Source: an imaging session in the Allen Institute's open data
# When easy reward ends, a motor cortex neuron wakes and noradrenaline axons swing more widely

For five minutes a mouse collected water that it was supposed to earn by activating one neuron in its motor cortex. The neuron seldom burst. The threshold for reward was so low that measurement noise did most of the work. Then the threshold was raised, and the mouse failed for the first time. Four seconds later the noradrenaline axons running through this patch of cortex began a long surge. Six seconds after the failure the neuron fired its first burst in a minute and a half, and for the remaining fifteen minutes it was four times as active as before.

This looks like learning in a single trial. But the neuron had been just as active before the task began, while the mouse was at rest. One simple reading is that effortless reward had put the circuit into a state in which this cell was quiet, and that failure ended that state. It happened once, in one mouse, but both the cortical cells and their noradrenaline input were in view.

## The system and the experiment

The locus coeruleus is a small brainstem nucleus that supplies the cortex with noradrenaline. Other work has shown that its axons follow arousal and movement, and are coordinated across millimetres of cortex (Collins et al., 2023, eLife). They also respond when sensory feedback violates expectation, and stimulating them can speed cortical plasticity (Jordan and Keller, 2023, eLife). They could therefore set the state of a circuit, tell it when to learn, or both.

A brain-computer interface is a good place to ask which, because the experimenter knows the one cell that matters. Fluorescence from this "conditioned neuron" moves a water spout toward the mouse. Mice typically learn to raise that cell's activity within minutes, while most neighbours change little (Daie et al., 2026, bioRxiv preprint).

Here a 16-week-old female carried a red calcium indicator, jRGECO1a, in cortical neurons and a green one, axon-targeted jGCaMP8s, in locus coeruleus neurons. A field of primary motor cortex 0.56 mm wide was imaged 19 times a second for 20 minutes. It held 101 identified neurons and a sparse web of axons, whose calcium stands in for noradrenaline release. The protocol normally targets layer 2/3, but this field's depth and the mouse's earlier training were not recorded.

Each of 112 trials began with the spout retracting and a tone. The neuron then had ten seconds to bring the spout back in nine steps, which lagged its activity by about 0.3 s. Licks registered only on contact, from about halfway in, and a lick at the arrived spout released water. The threshold went up at about trial 34, dividing the session into an easy and a hard phase. Below, a "burst" is a calcium transient well clear of the noise, and ± gives the standard error.

## 1. The conditioned neuron switched on at the first failure

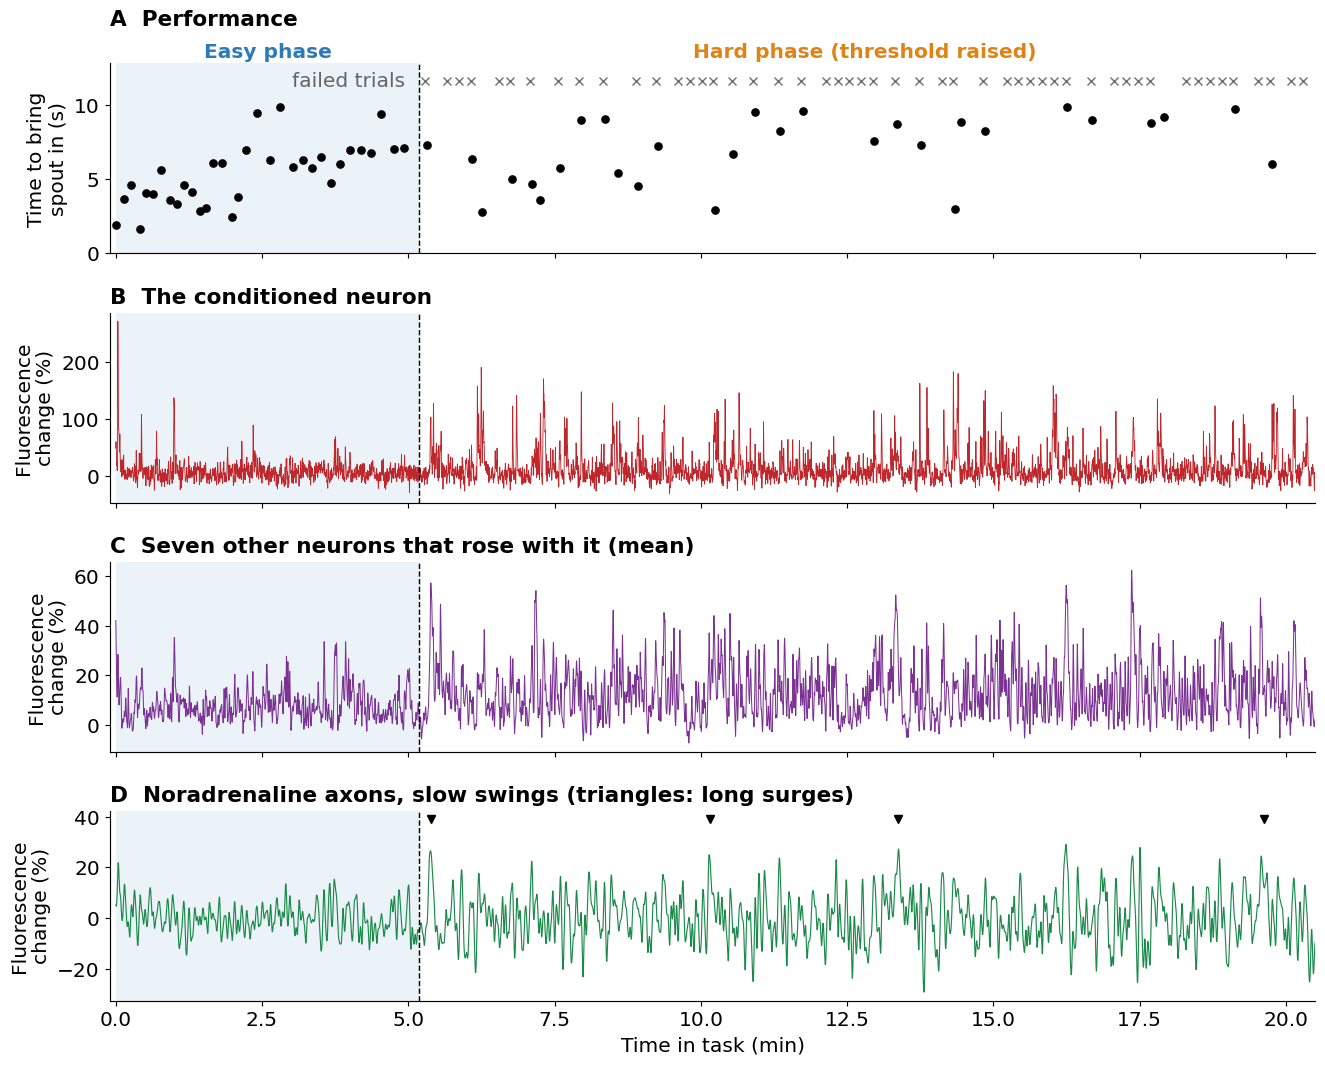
In the easy phase the mouse won all 33 trials, although the conditioned neuron burst during only 6 of them. Even when the cell was quiet, its noisy signal lay above threshold 41% of the time, enough to walk the spout in. At about trial 18 the spout was made slower, and the median wait grew from 3.8 to 6.8 s. Delay alone did not rouse the neuron. Its rate slipped from 3.6 to 1.4 bursts per minute.

Failure was followed by an abrupt change (panel B). The rate averaged 2.3 bursts per minute over the easy phase and 9.7 over the hard phase, and the step between them falls within trials 33 to 35. A burst was now nearly always needed, though often not enough: 28 of the 29 hard-phase successes contained one, as did 33 of the 50 failures. Replayed against the raised threshold, the cell's easy-phase activity would have won about 2 trials in 33. The mouse actually won 29 of 79.

The cell had not simply drifted into focus, since its baseline brightness changed by 2%. Nor was it merely spending less time suppressed by drinking. During trial periods without licking it produced no bursts in 73 s of the easy phase, and 8.1 per minute in the hard phase. During licking the rates were 4.0 and 13.2.

The first three bursts came before the hard phase had delivered a single reward, so a change in the input reaching the cell probably set them off. They did earn water, however, and reinforcement may have helped to keep the activity going.

## 2. Seven scattered neurons rose with it

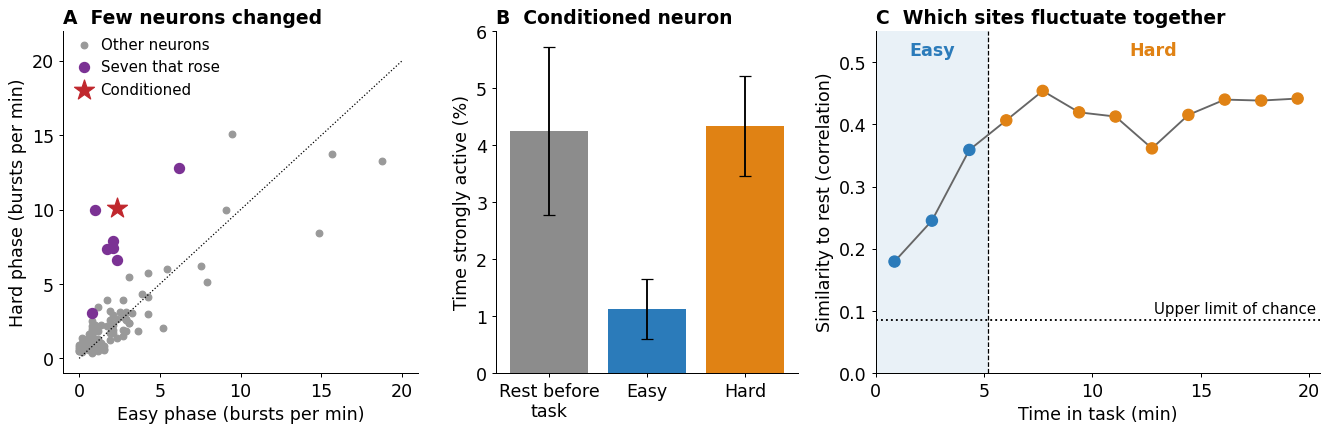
The change was sparse, but it was not confined to the conditioned cell (panel A). Seven other neurons increased reliably, from an average of 2.2 to 7.9 bursts per minute. Two decreased. The 93 neurons outside the rising group averaged 2.1 bursts per minute before and 2.2 after, so there was little sign of a general rise in activity.

The conditioned neuron had the second largest increase. The largest, from 1 to 10 bursts per minute, belonged to a cell 300 µm away that had no control over the spout. The seven lay 75 to 365 µm from the conditioned neuron, too far to be spill-over of its light, and across the field the size of the change was unrelated to distance. Their switch was less clean than the conditioned cell's. They had already crept up from 1.5 to 3.0 bursts per minute before the first failure, and reached 6.3 in the ten trials after it.

Neurons whose moment-to-moment activity resembled the conditioned cell's in the hard phase tended to rise more (rank correlation 0.33), although resemblance in the easy phase predicted little (0.14). The rising cells may share an input, perhaps one tied to a posture or movement that the mouse took up when water stopped coming. Body movement was not measured, so this is a guess.

## 3. The neuron returned to its resting level and went no further

Forty sites in the field, including the conditioned neuron, were also monitored for 2.4 minutes before the task. At rest the conditioned neuron was strongly active, more than 60% above its baseline brightness, 4.2% of the time. That fell to 1.1% in the easy phase and recovered to 4.3% in the hard phase (panel B). Rest and the hard phase cannot be told apart by this measure.

The surrounding network followed a different schedule. The pattern of which sites fluctuate together resembled the resting pattern throughout, with a correlation of 0.65 in the easy phase and 0.68 to 0.76 in equally long stretches of the hard phase. A finer pattern remains once fluctuations common to the whole field are set aside. Its match to rest climbed from 0.18 to 0.36 within the easy phase, then stayed between 0.36 and 0.45 (panel C). Most of this drift toward rest came before the first failure.

Practice added nothing measurable. Across thirds of the hard phase the neuron produced 9.5, 10.2 and 9.3 bursts per minute, and the mouse succeeded on 44%, 42% and 23% of trials. The mouse may also have been losing interest. Its licks fell from 169 per minute in the easy phase to 93, 57 and 34 across those thirds, and it licked less even with the spout in reach.

Nor did success breed success. A rewarded trial was followed by another 17% of the time, whereas a failure was followed by success 49% of the time. That difference was not predicted in advance, but it fits the idea that reward damps whatever drives this cell.

Two things qualify the return to rest. The conditioned neuron may have been chosen because it looked active at rest, which would inflate its resting figure. And the two rising companions that were also monitored at rest overshot their resting activity by about half or more. The hard phase was therefore more than a copy of rest. Still, a comparison of early with late trials alone would have credited this neuron with learning that the session does not establish.

## 4. The noradrenaline axons burst together, then dip

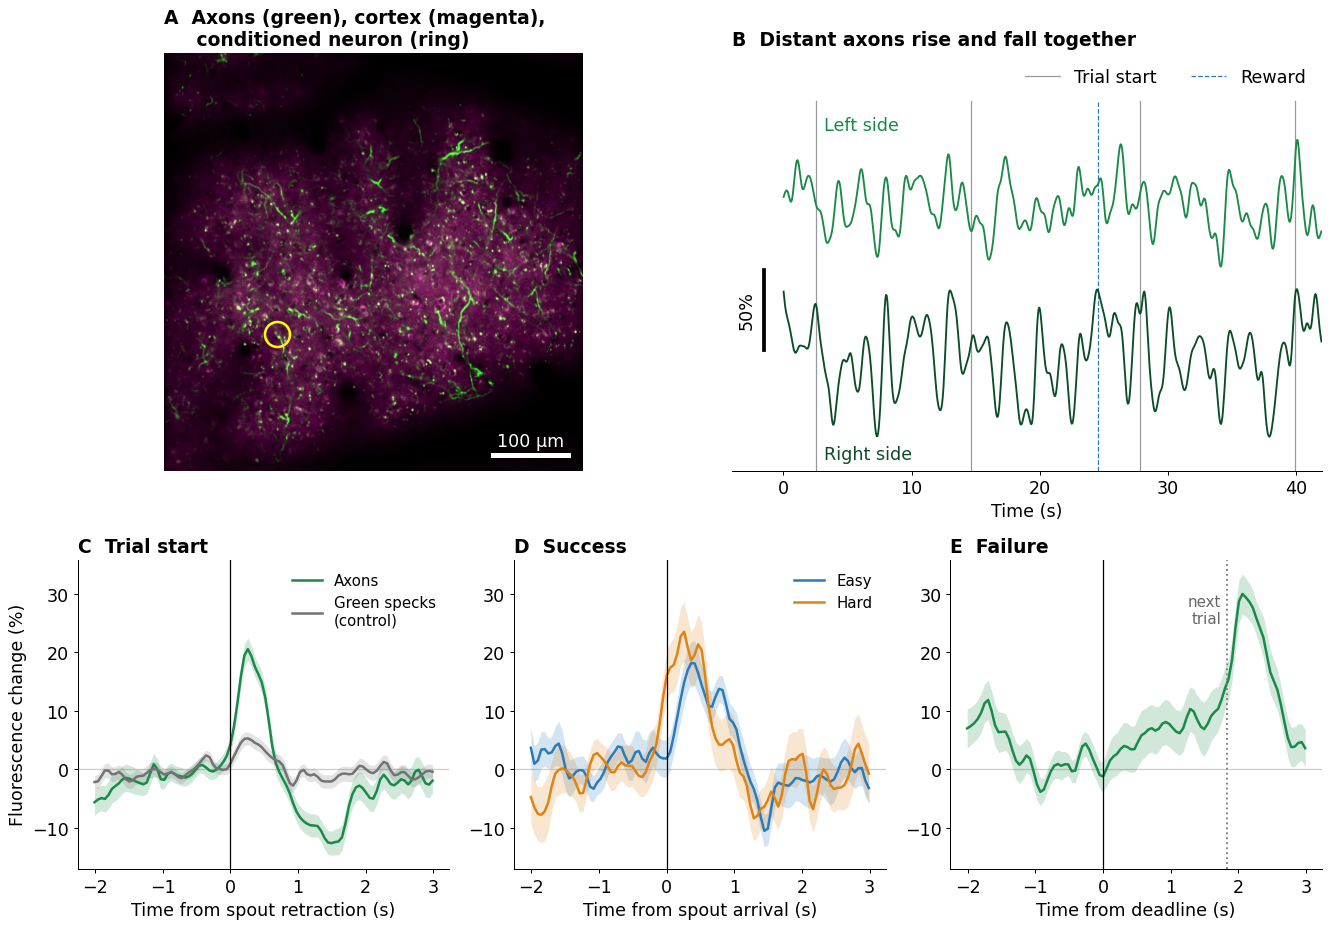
The axons were not followed one at a time. Light from patches overlapping them is pooled here, so the timing of their responses is firmer than the exact percentages. Pools on the left and right of the field, about 290 µm apart, rose and fell together (panel B). Their correlation was 0.43 despite heavy noise, against less than 0.05 by chance, and it was just as strong between task events. This patch of cortex receives a largely common noradrenergic signal, although some of the fibres may be branches of one cell.

At trial start the axons brightened to a peak of 21% about a quarter of a second after the spout began to retract. They then fell 13% below their previous level at 1.5 s (panel C). The rise appeared on 85% of trials. It was similar in both phases and did not predict whether the trial would succeed.

The dip implies that the axons have ongoing activity that can be withdrawn. Locus coeruleus neurons are known to inhibit themselves through α2 adrenergic receptors that open potassium channels (Toyoda et al., 2025, eLife). That brake may contribute, though it was not tested here. The same rise was followed by a dip at least twice as deep in the hard phase, so the size of the burst alone does not set it.

The axons also burst when the spout arrived and water flowed, by 16 ± 3% over half a second (panel D). They gave no burst when the deadline passed on a failed trial (4 ± 3%, panel E). Nothing marked that moment for the mouse, and the burst came only with the next retraction, 1.8 s later.

Thin axons are vulnerable to movement artefacts, but movement explains little of this. Sideways brain motion accounted for 7% of the signal's variance. Fixed red structures, which would reveal a shift in focus, changed by about 1% at trial start. Bright green specks, some of which may be axons cut end-on, changed about a quarter as much as the fibres.

## 5. The axons burst with the neuron, and as the mouse starts to move

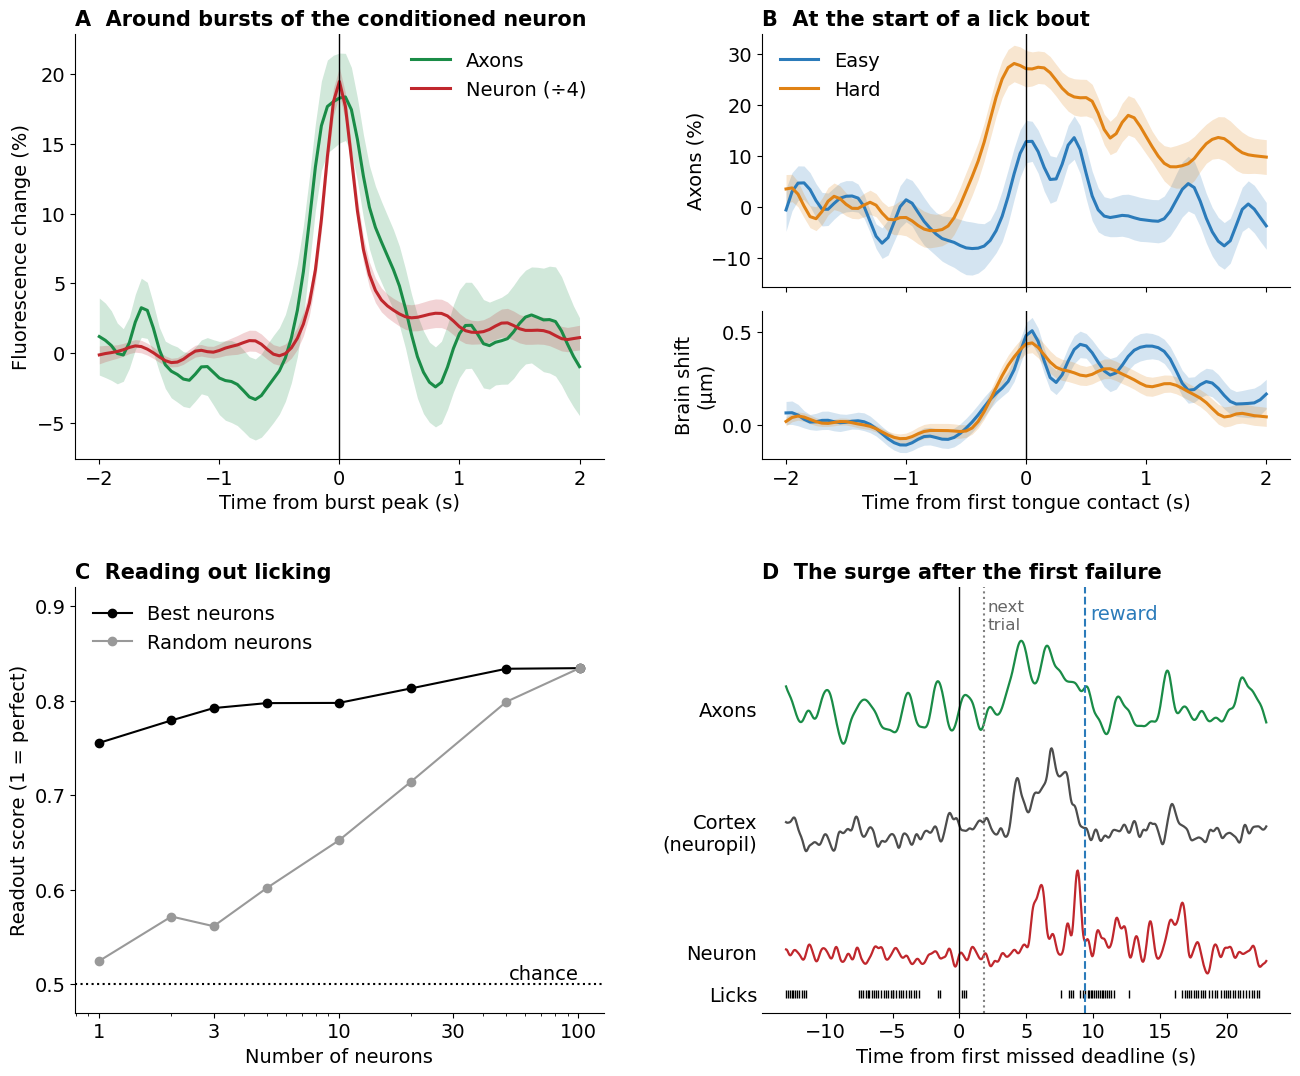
A teaching signal might be expected to arrive after the conditioned neuron has done its job. These axons were already active while it fired. Around 95 hard-phase bursts of the neuron, all away from trial starts and rewards, the axons rose by 16 ± 3% (panel A). The rise was much the same when the spout had not recently moved (19%) and when the mouse was not licking (17%). Any lead of axons over neuron was 0.15 s or less, too little to interpret with two different indicators.

The conditioned neuron had no private line. Between task events, 46 of the 101 neurons fluctuated with the axons and one fluctuated against them. With stricter removal of background light the counts were 37 and 6. The population average followed the axons with a correlation of 0.55, and the conditioned neuron ranked fourteenth. Both structures probably receive a common drive related to arousal or the start of movement.

Licking supports this. In the hard phase the axons rose by 24 ± 3% in the third of a second before the tongue first touched the spout (60 bouts, panel B). They did so even when no spout step had just occurred and when the bout earned nothing. But the brain was already shifting by then, presumably as the jaw and tongue began to move. The axons led that motion by only about 0.1 s, too little to show that they anticipate the act.

In the easy phase the brain shifted in much the same way, yet the axons did not rise until about the moment of contact (−2 ± 4% beforehand, 36 bouts). Motion of the image is therefore an unlikely source of the early rise. One guess is that hard-phase bouts were separate attempts, each begun with a jolt of arousal, whereas easy-phase licks belonged to a routine.

Even the reward burst varied with action. It was 25% when the mouse had not been licking steadily beforehand, and 8% when it had.

In other work, cortex-projecting locus coeruleus neurons signal reward prediction errors (Su et al., 2026, Nature). The evidence for that here is mixed. Scarce hard-phase rewards took the axons to a higher level than routine ones did (22% against 12% above their running mean). But the rise from just before the reward did not differ reliably (19% against 14%). A larger reward burst also failed to predict more activity in the conditioned neuron on the next trial, though 29 rewards could reveal only a strong effect.

## 6. Other neurons carry the licking

About a quarter of the neurons, 24 of 101, became more active in the first second of a lick bout. The strongest of them began rising about 0.3 s before the tongue touched the spout and peaked about 0.5 s afterwards.

A few cells held most of the available information (panel C). On a scale where 0.5 is chance and 1 is perfect, the best single neuron told licking from non-licking half-seconds with a score of 0.76 on held-out data. The best three reached 0.79 and all 101 reached 0.83. It took about 50 randomly chosen neurons to match the best three. Licking also shakes the brain, and that motion alone scored 0.81. With its contribution removed, the population still scored between 0.7 and 0.8.

The conditioned neuron was no use for this readout (0.45). Yet it was one of about ten cells that rose in the half-second before a bout's first contact, along with several of its seven companions. Their activity belongs to the start of action more than to the licking itself. For the conditioned cell this is partly built in, because its bursts bring the spout closer and so invite a lick. The mouse was evidently not solving the task simply by licking more.

## 7. The axons swung more widely once reward was scarce

The axons' average brightness did not step up when the task became hard. It was the same to within 1% over the 100 s on either side of the change. What changed was its steadiness. Swings lasting seconds more than doubled, from a standard deviation of 3.9% to 8.5% (panel D of the first figure). The difference remained outside trial starts, rewards and the largest surges, while slow brain motion became smaller. The swings were widest in the last five minutes, when the mouse licked least, so they may reflect waning engagement as well as scarce reward.

The surrounding cortex had brief surges of activity late in the easy phase, but its four largest, lasting 5 to 7 s, all came in the hard phase. In these the axons held about 20% above their mean, a level they also reached at a few other times, with none of the quick reversal seen at trial start. A quarter of the neurons reached their highest activity of the whole session around these episodes, which made up under 3% of the time. The brain shifted by about a micrometre in each, so they may have been bouts of whole-body movement such as struggling or grooming.

The first of them is the event with which this account opened (panel D of the last figure). The spout withdrew without giving water 1.8 s after the first missed deadline, and the axons rose at 3.6 s. The conditioned neuron burst at 6.3 s, and water arrived at 9.4 s. It is tempting to conclude that noradrenaline released the circuit from its quiet state. One occurrence cannot show that, and the movement or its cause could have driven both.

## What the session adds

In this mouse, the loss of reliable reward coincided with two changes. A small, scattered group of motor cortex neurons became active, the conditioned cell returning to its resting level. The noradrenaline axons went from fairly steady to widely swinging, and rose earlier at the start of lick bouts. The wider network had already been drifting toward its resting pattern. The threshold was raised only once and never lowered, so its effects cannot be separated from those of passing time or fading thirst.

A plausible guess is that this is a step that comes before learning. Failure would restore variable activity, which gives reward something to select from, and noradrenaline would arrive at the moments when the candidate cells fire. In this session the variable activity came back, but no further gain followed within the fifteen minutes observed.

